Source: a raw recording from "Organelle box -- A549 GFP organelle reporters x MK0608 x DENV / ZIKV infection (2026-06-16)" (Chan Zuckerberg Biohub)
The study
Live human A549 lung adenocarcinoma cells carrying a GFP organelle marker and an mCherry virus reporter are filmed in 3D by spinning-disk confocal, with or without dengue or Zika virus, in MK-0608 (an inhibitor of viral genome replication) or DMSO vehicle.

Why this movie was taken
It is an uninfected, drug-treated control (MK-0608, 30 µM), to compare with uninfected DMSO and with Zika-infected wells with or without drug. Top left: GFP-SEC61B, endoplasmic reticulum. Top right: label-free phase, one plane. Bottom left: mCherry pAL17, a Zika translocation sensor; from general knowledge, not the record, such sensors are ER-anchored and enter the nucleus once cut by viral protease. Bottom right: merge, GFP green, mCherry magenta. There are four frames, 0, 6, 12 and 18 h after the first; 0.353 µm per pixel. GFP is a maximum projection that may not span the whole cell depth. Fluorescence is shown at gamma 0.7 with fixed contrast, and bright parts can saturate; bleaching, drift and focus are uncorrected. Cells may move, divide or detach unseen between frames. Fields of one well may overlap and are not independent replicates.

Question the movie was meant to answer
Without virus but with the drug, what do the cells, the ER marker and the sensor look like over 18 h, and does anything change?

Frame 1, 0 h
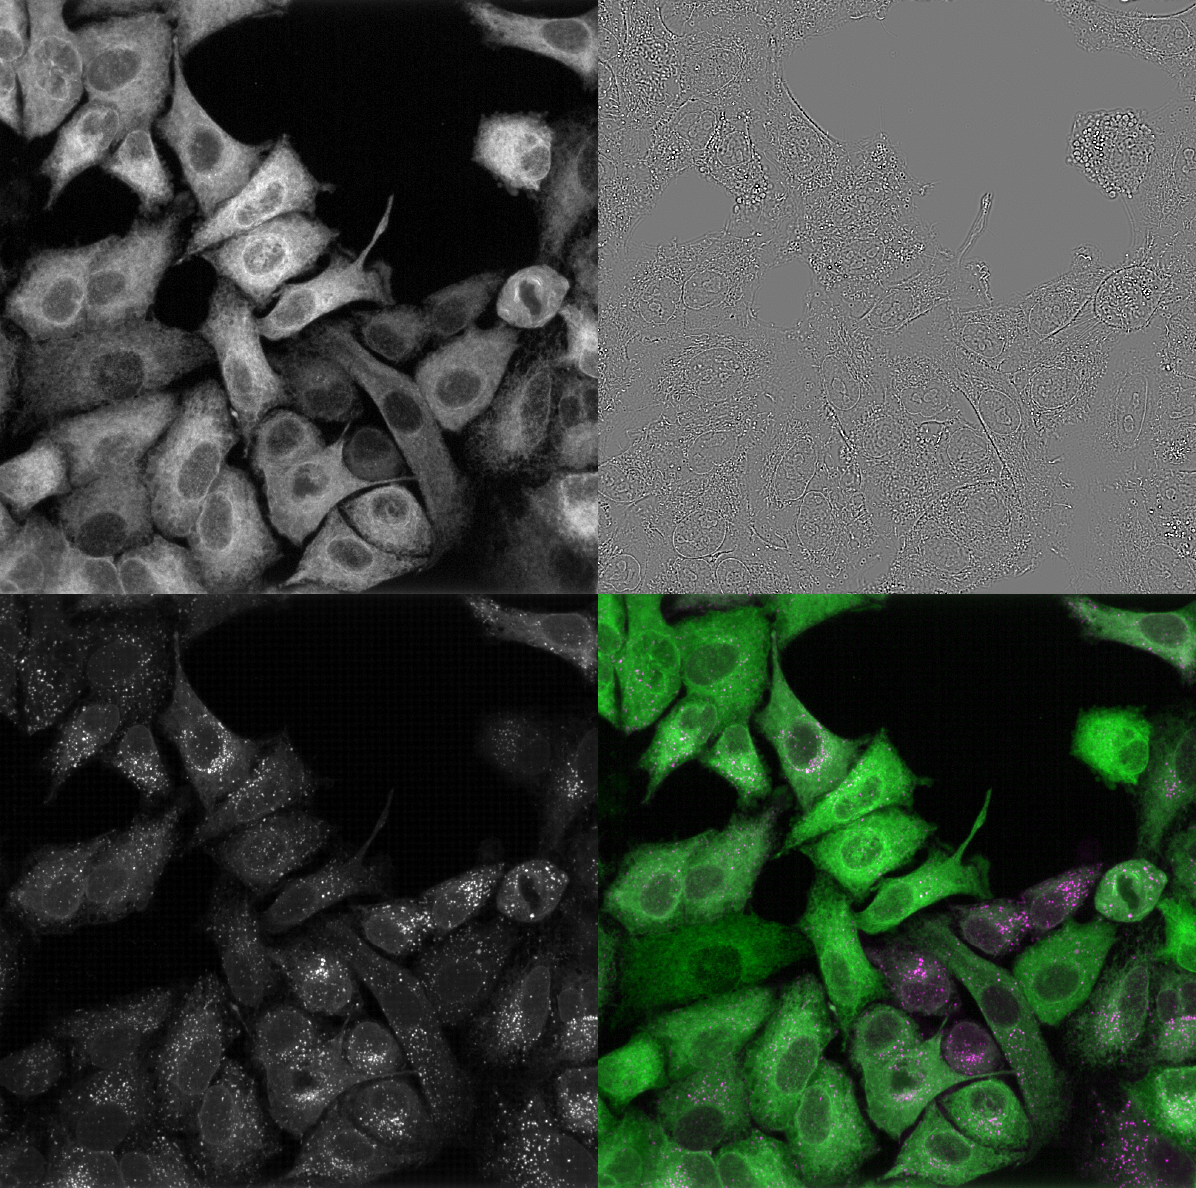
These A549 lung carcinoma cells carry two ER-based reporters. GFP-SEC61B, a subunit of the protein-import channel, marks the ER network and the nuclear envelope continuous with it. pAL17 should sit on the ER until the Zika protease cuts it and frees mCherry to enter the nucleus. MK-0608 is a nucleoside inhibitor of the viral polymerase; with no virus here it has no viral target, so this well asks whether the drug alone disturbs growth or the ER, or makes the sensor report falsely.

At the start the cells look largely healthy, spread in a patchy monolayer with open substrate to migrate into. SEC61B fills the cytoplasm, thinning toward the edges, and rims the nuclei, some of them already lobed, with no obvious collapse of the ER. The sensor shows no sign of cleavage: a faint mCherry haze lies over cytoplasm and nuclei at about equal strength, without nuclear filling. Bright, often perinuclear puncta are probably lysosomes or aggregates holding mCherry, though no marker identifies them. Expression varies, with some cells sensor-rich but SEC61B-poor and one broad cell without detectable sensor. One rounded cell excludes both reporters from a central bar, as expected for a metaphase plate, so division probably continues. A granular, rounded cell at the gap may be stressed or loosely attached.

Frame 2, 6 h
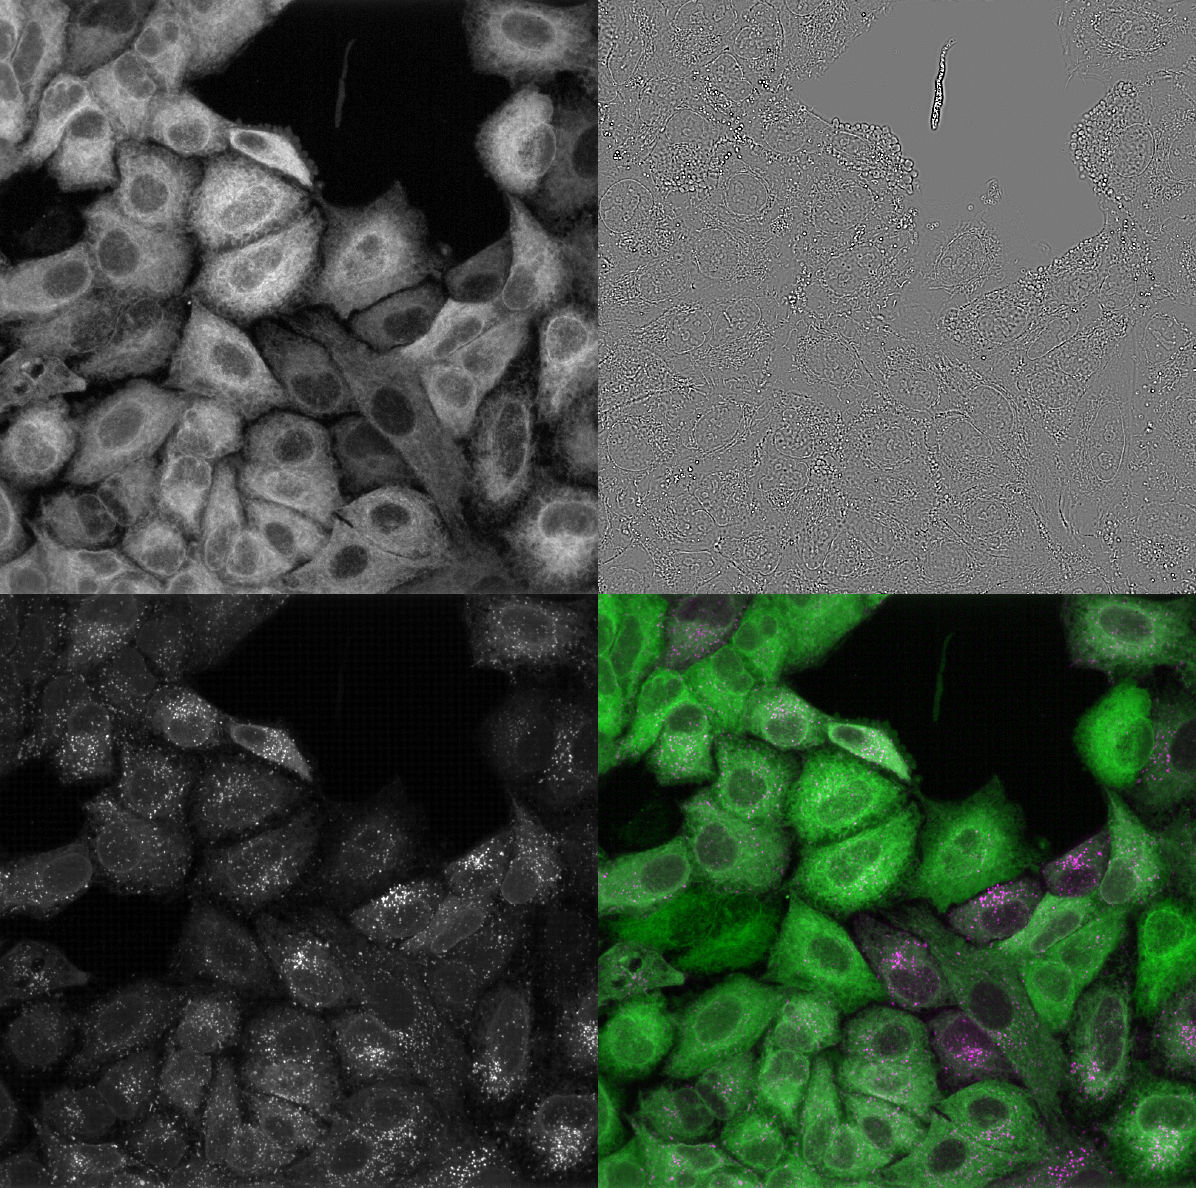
The uninfected cells keep moving, spreading and dividing under MK-0608, and uncovered substrate falls from about 25% to 14% of the field. A broad SEC61B-rich cell, probably the elongated one that was reaching into the gap, now occupies substrate that was mostly bare.

The best sign of division comes from the broad cell lacking sensor. Where it had one nucleus, two now lie side by side in cytoplasm that still has no detectable mCherry, so the missing reporter works as a lineage tag. The rounded mitotic-looking cell is gone; two flattened cells with a similar sensor-to-SEC61B ratio lie nearby and are probably its daughters, and a SEC61B-rich, sensor-poor neighbour has apparently also become two. The 6 h interval hides the divisions themselves. More small, closely packed cells lower in the sheet fit either proliferation or inward migration.

The granular cell at the gap stays granular at its beaded edge but is broader, which weakens my earlier suggestion that it was detaching.

SEC61B still forms cytoplasmic ER and nuclear rims. mCherry stays as haze and puncta without filling nuclei, even in the sensor-rich cells, so there is no sign of false cleavage. One small angular cell has hollow, vacuole-like spaces, perhaps local stress.

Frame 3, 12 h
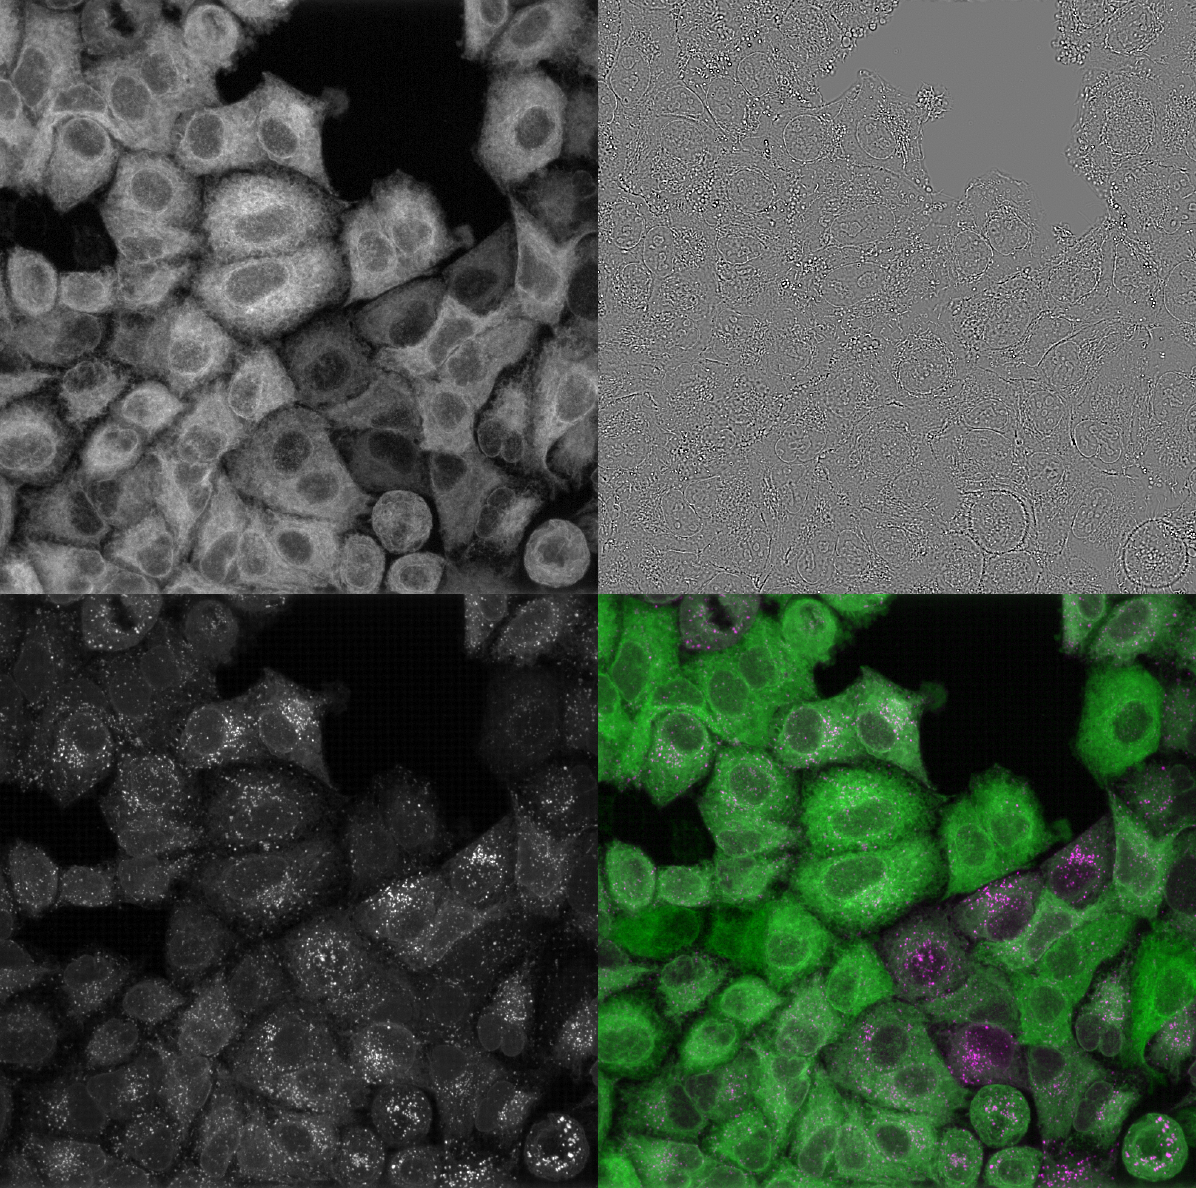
The sheet keeps proliferating under MK-0608, and uncovered substrate shrinks a little further, to about 11% of the field. Several cells have rounded up. At the upper edge a sensor-bearing cell has a central zone free of both reporters, suggesting condensed chromosomes. Of two smooth spheres in the lower sheet, each a little over 20 µm across, one has a similar reporter-poor centre with its mCherry puncta pushed into a ring; the other shows no clear chromosome-shaped gap. Mitotic rounding is the likeliest reading, though detaching or dying cells can also round. The broad SEC61B-rich cell at the gap is replaced by a compact pair with similar SEC61B-rich, sensor-poor content, probably its daughters. The two sensor-negative nuclei now sit in separate cells, supporting a completed division there.

At the gap margin, a compact, bright cell has flattened and pushed an edge into open substrate; thinning alone could explain its dimmer signal. Two cells in the lower sheet have lobed nuclei. Lobed nuclei were also present at 0 h and occur in uninfected DMSO wells, so they do not point to the drug.

SEC61B still marks cytoplasmic ER and nuclear rims. In one sensor-rich cell, mCherry puncta now overlie the nucleus. Discrete spots, probably above or below it, do not suggest sensor cleavage; no convincing nuclear filling appears elsewhere.

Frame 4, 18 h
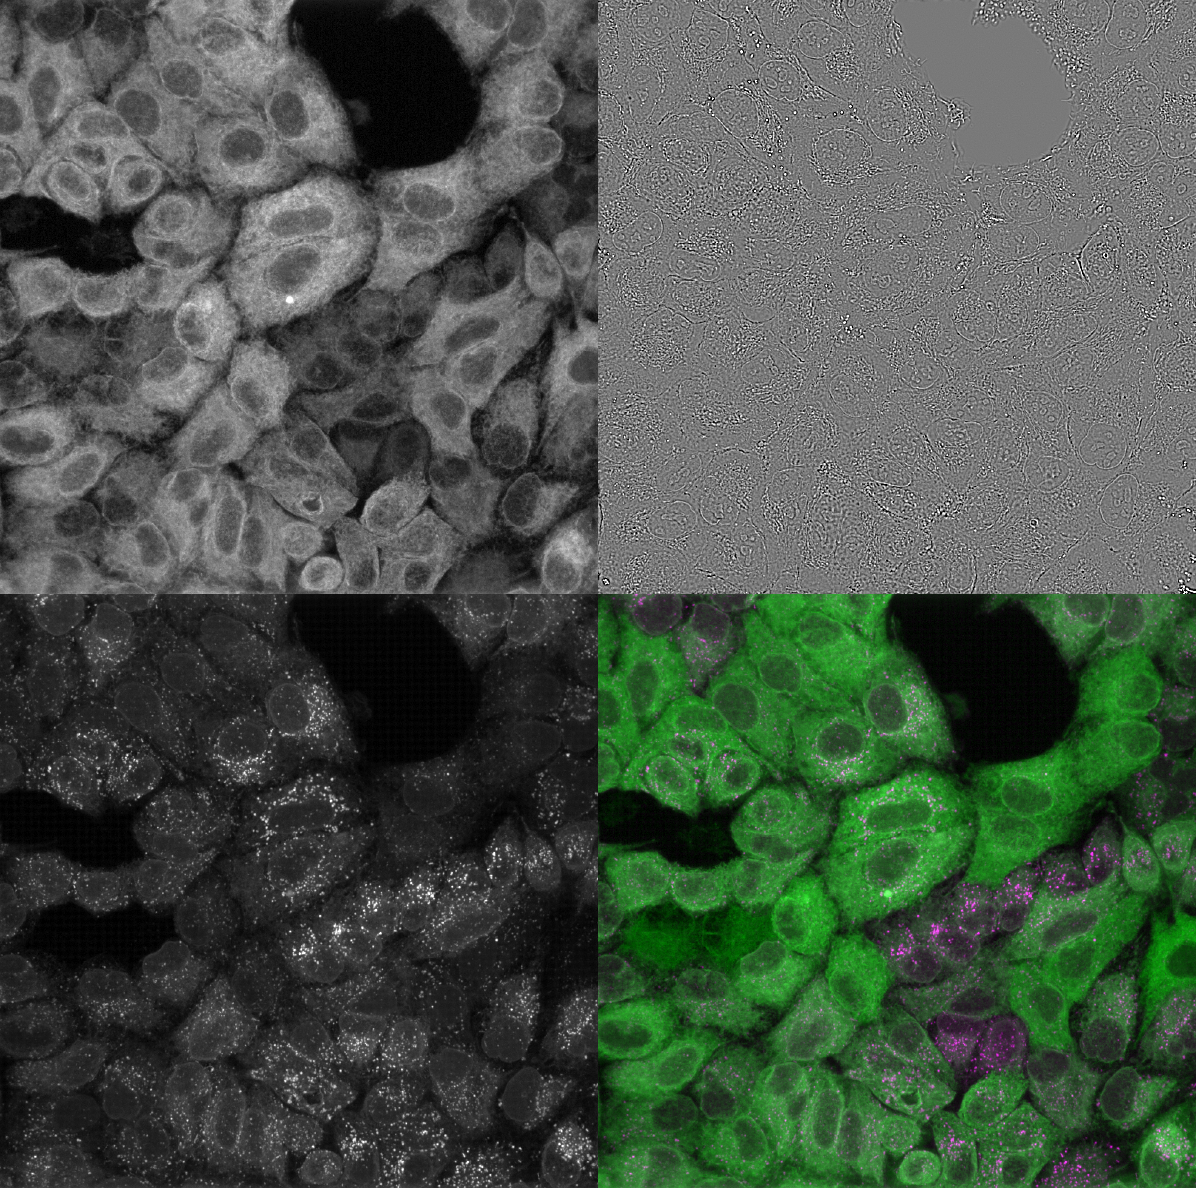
The cells go on dividing under MK-0608. Three sensor-rich, SEC61B-poor cells along the diagonal at 12 h are replaced by a chain of about six smaller ones, and a similar cell below is now a pair; inheritance of this unusual reporter ratio makes division likelier than migration. The once-granular, SEC61B-rich, sensor-poor cell across the gap has also become two, so what looked stressed at 0 h probably went on to divide. Two sensor-bearing cells lie where the upper rounded cell stood, supporting metaphase. The lower spheres are gone or flattened, fitting mitotic exit, though cells could have been exchanged unseen.

The SEC61B-rich pair has spread along the gap and, with its neighbours, narrows it to a smooth-edged opening; only about 7% of the field is still uncovered. One lobed-nucleus cell's position now shows a single nucleus with a shallowly indented edge, which fits one lobed nucleus better than two.

ER and nuclear rims persist. One compact SEC61B spot, perhaps an aggregate, and one SEC61B-rimmed hollow in another cell are isolated. In the lower sensor-rich pair, the haze over the nuclei is no brighter than over the cytoplasm, so cleavage is not evident. No obvious damage appears under the drug; subtle slowing needs the DMSO comparison.

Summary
A549 lung carcinoma cells spread, migrate and divide while maintaining an ER network that SEC61B marks in the cytoplasm and around nuclei. The pAL17 sensor should stay on that ER unless Zika protease releases its mCherry into the nucleus. At 0 h the sheet is patchy, and a rounded cell has a reporter-free bar like a metaphase plate. By 6 h probable daughters with its reporter ratio lie nearby, and a cell without sensor has two nuclei instead of one. At 12 h a SEC61B-rich gap cell is replaced by a pair, and several rounded cells suggest more mitosis. By 18 h the central sensor-rich, SEC61B-poor cells have increased from about four to eight, and the once-granular gap cell has become two. Nuclei in view rise from about 40 to about 75 by eye, and uncovered substrate falls from 25% to 7%; movement and proliferation probably both contribute. ER organisation persists, and mCherry remains as haze and puncta without nuclear filling. Divisions themselves fell between frames.

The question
The movie answers this for uninfected, drug-treated cells: ER and nuclear rims persist in all four frames, and the sensor stays off. mCherry haze over nuclei stays about equal to that around them, with no rise over 18 h, whereas many nuclei fill brightly by 12–18 h in an untreated Zika-infected well. A published Zika-cleaved reporter likewise stayed out of nuclei in mock-infected cells (PMC5850402). The main change is a growing, spreading sheet, with likely divisions in every interval. Mean sensor haze rises slightly, but also in uninfected DMSO fields, so it does not point to the drug. A similarly patchy DMSO field also filled in, from 30% to 1% uncovered; one field per condition cannot show whether MK-0608 slows growth. Vacuole-like spaces and one SEC61B spot are isolated; lobed nuclei also occur in DMSO. Subtle effects need replicate wells and quantification.

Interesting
1. About four central sensor-rich, SEC61B-poor cells persist through 12 h, then become about eight by 18 h. They may be clonal relatives with partly synchronised cycles. Confidence is moderate for division, low for synchrony. Imaging every 10 minutes with lineage tracking and a cell-cycle reporter, with and without drug, would test this.

2. Bright mCherry puncta are present throughout without virus, and in the uninfected DMSO wells too, so they need neither infection nor drug. ER-phagy or other lysosomal delivery could leave acid-resistant mCherry there; aggregates are an alternative. Confidence is high for puncta, low for identity. LysoTracker or LAMP1 co-imaging, and autophagy inhibition, would distinguish these.

3. One SEC61B-expressing cell has no detectable sensor, and neither do its two probable daughters. The sensor may be lost or stably silenced in this lineage, making such cells blind to infection in this assay. Confidence is high for absence of signal, low for the cause. Sorting sensor-negative cells, testing for the integrated gene and seeing whether expression returns would decide.

